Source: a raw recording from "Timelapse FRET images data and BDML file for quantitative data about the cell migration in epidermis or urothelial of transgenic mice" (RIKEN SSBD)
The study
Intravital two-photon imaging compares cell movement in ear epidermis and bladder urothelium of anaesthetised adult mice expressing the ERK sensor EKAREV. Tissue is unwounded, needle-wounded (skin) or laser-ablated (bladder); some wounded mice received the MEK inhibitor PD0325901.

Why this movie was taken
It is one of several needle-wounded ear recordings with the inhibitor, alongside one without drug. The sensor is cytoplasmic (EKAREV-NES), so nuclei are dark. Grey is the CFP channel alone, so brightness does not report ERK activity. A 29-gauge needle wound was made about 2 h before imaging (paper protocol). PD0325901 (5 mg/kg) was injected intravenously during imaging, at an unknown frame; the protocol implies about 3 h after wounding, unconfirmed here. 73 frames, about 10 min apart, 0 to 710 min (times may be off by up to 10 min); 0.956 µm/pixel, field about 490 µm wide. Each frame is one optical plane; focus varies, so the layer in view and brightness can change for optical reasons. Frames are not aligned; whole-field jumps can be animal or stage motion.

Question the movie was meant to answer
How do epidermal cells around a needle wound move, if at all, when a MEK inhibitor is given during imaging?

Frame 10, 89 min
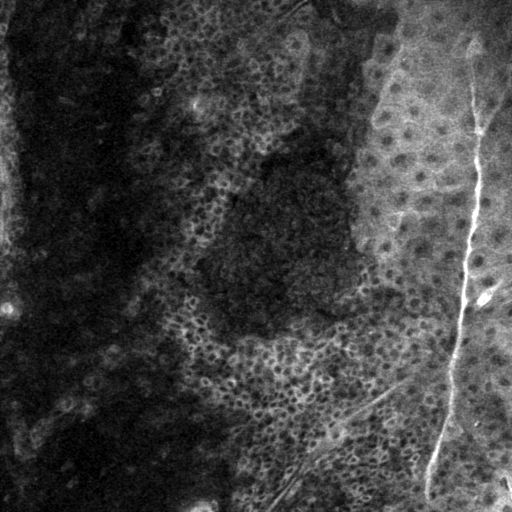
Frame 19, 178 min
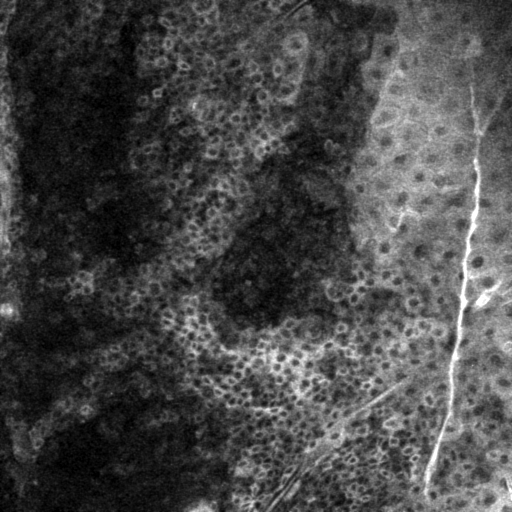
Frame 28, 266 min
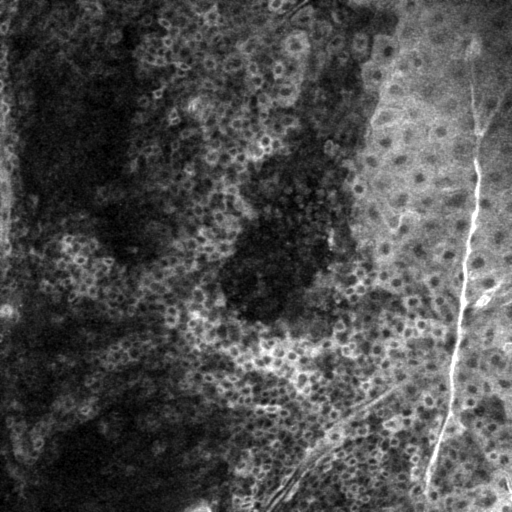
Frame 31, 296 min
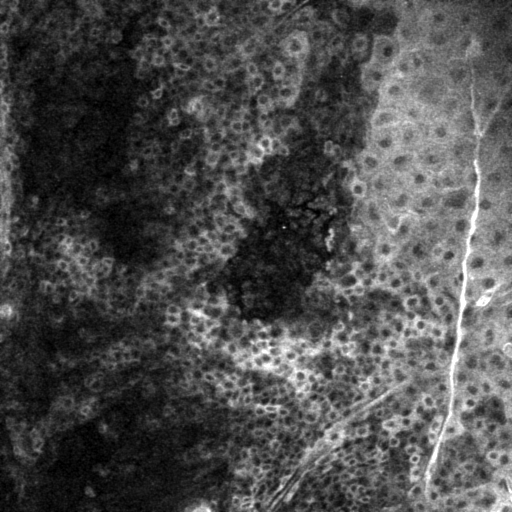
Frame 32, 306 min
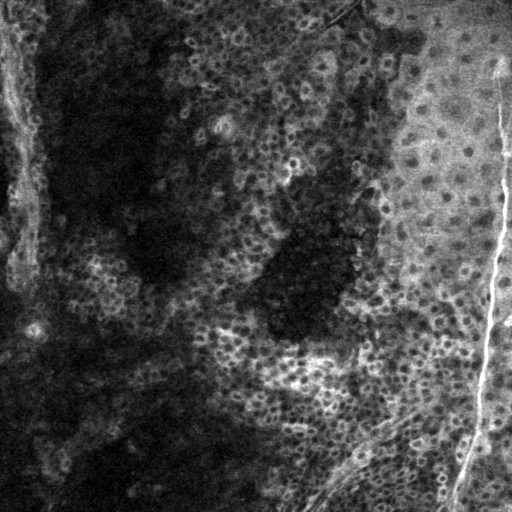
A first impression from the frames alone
Sheet speeds up after the likely injection time, then fades over hours. Seen: tracked rows go from about 1 to 2 µm/h early to 2 to 4 µm/h at about 180 to 360 min, then fall to about 1.5 µm/h with the gap still open. Inference: if drug arrived near 60 min, starting and accelerating the flow may need less MEK-ERK activity than sustaining it, or inhibition was delayed or partial. Waning could also come from crowding at the edge or deteriorating tissue, and injection time is unknown.

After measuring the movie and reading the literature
Skin cells speed up, then stall near wound
Skin cells beside a needle wound crept towards it, sped up for about four hours and then slowed while the gap was still open; the one untreated wound sped up in the same way but mostly kept its pace, so the early speeding up looks like ordinary healing, and the slowing fits a MEK inhibitor given later than assumed, though neither the injection time nor drug action could be tested.

What could not be tested comes first. These movies hold one channel and no injection mark, so neither drug action nor its timing can be measured, and there is only one undrugged wound.

What is seen is solid. Epidermis beside this needle wound moves as a coherent sheet towards the gap. In 45 of 45 tracked windows on the left and lower margins, speed rises and then falls. The median goes from about 0.9 µm/h to 2.8 near 225 min and to about 1.0 by 385 min. Kymographs show the same bends, and the result survives changes of drift reference, window, lag and tracking direction. The gap is still about half its first size when movement has nearly stalled. The right margin does not take part.

The other movies change what this means. The untreated wound starts as slowly and speeds up over the same four hours (141 of 149 windows), so acceleration is probably ordinary start-up and says nothing by itself about the ERK activity it needs. The untreated wound then mostly keeps its pace: 19 of 132 windows fall by 40% or more, against 107 of 111 and 95 of 122 in the two other inhibitor wounds. Those wounds slow at different times, about 135 and 345-435 min. One result counts against a clean contrast: the untreated wound's left margin also slows with the gap open, from 1.68 to 0.78 µm/h. Local stalling is therefore possible without drug.

The simplest account, at about 60%, is that the inhibitor brakes a sheet already under way and that injection times differed between animals. Here it may have come near the field jump at 296-306 min, about 40-50 min before the sharpest drop. This is inference, and a dip at 285 min hints that slowing may have begun earlier. Early injection with delayed action remains possible.

The effect is already in print. A review that I opened, PMC6387119, says the MEK inhibitor stopped migration of needle-wounded epidermis but not urothelium, citing Sano and colleagues 2018, probably the source paper, which was not available. Only the time course within these movies is left as possibly new, and that paper may plot it.

One loose end is movie 20150921, where 119 of 167 windows regain speed about three hours after slowing, though the lower margin does not. Drug clearance is one untested explanation. The decisive test is to find the frame where FRET/CFP drops in each animal and align the speed curves to it.

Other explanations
1. The reader's reading: drug near 60 min, start-up needing less MEK-ERK than upkeep. About 9%. For: the protocol hint and the shape of the curve. Against: the ramp matches the undrugged ramp (1 control), and 20150917 falls abruptly at about 135 min.
2. Delayed or partial inhibition after an early injection. About 10%. Not excluded. Against: the drop within 20-40 min in main and the abrupt fall in 20150917.
3. Local crowding, geometry or normal stalling of a margin. About 13%. For: 1 of 4 control margins, the left, slows from 1.68 to 0.78 µm/h with the gap open. Against: 3 of 4 control margins do not, and the control median is about 2.1 µm/h at a gap near 11,000 µm², where main is about 1.0 (areas approximate).
4. Tissue or anaesthesia decline. About 6%. For: long imaging. Against: the control holds speed longer, and 20150921 partly regains speed.
5. Focal plane or drift artefact. About 2%. Against: the fall is within a continuous segment, the same cells are recognisable across 306 min, matching is good (median correlation 0.8-0.9) and the profile is independent of reference and direction.

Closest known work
Nearest opened: PMC6387119, a review reporting the probable source study; needle-wounded epidermis, and inhibitor blocks migration. Left as new: only the within-movie time course (ramp, open-gap slowing, differing times). Differs: its 6 µm/h is higher than my window-averaged 2-3 µm/h.
PMC4337632 (opened in passages): same sensor in mouse ear skin, ERK waves parallel to the wound edge, router wound imaged from 12 h. Differs: no inhibitor effect on migration speed in the passages read.
PMC7723264 (opened in passages): scratch-wounded back skin imaged from 16 h; cells nearer the wound move faster (median 0.05 µm/min within 0.5 mm) once a jammed phase is overcome. Differs: no MEK inhibitor, no early hours.
PMC7935486 and PMC12377714 (not opened): ERK waves in other collective migration.

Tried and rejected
Could projection, averaging or excerpting make the pattern? Each frame is one chosen plane from a stack, so layer changes can alter which cells are followed; the drop is inside one continuous segment and repeats in backward tracking, so this is unlikely but not excluded. Windows of about 40 µm average several cells, which lowers speed relative to single-cell values but does not create a rise and fall. Projection on a fixed wound centre can misstate speed for irregular gaps (20150921, 20150917). Lags never cross the two field jumps. The right-hand sheet's near-zero speed is not an independent null because it is the drift reference; two other references agree. A texture-based gap area failed on the main movie and was replaced by an intensity threshold, unreliable in the control after about 500 min. The injection frame could not be located: no handling event is visible in frames 26-52 of 20150921. FRET alignment, the decisive test, cannot be run on these one-channel movies.

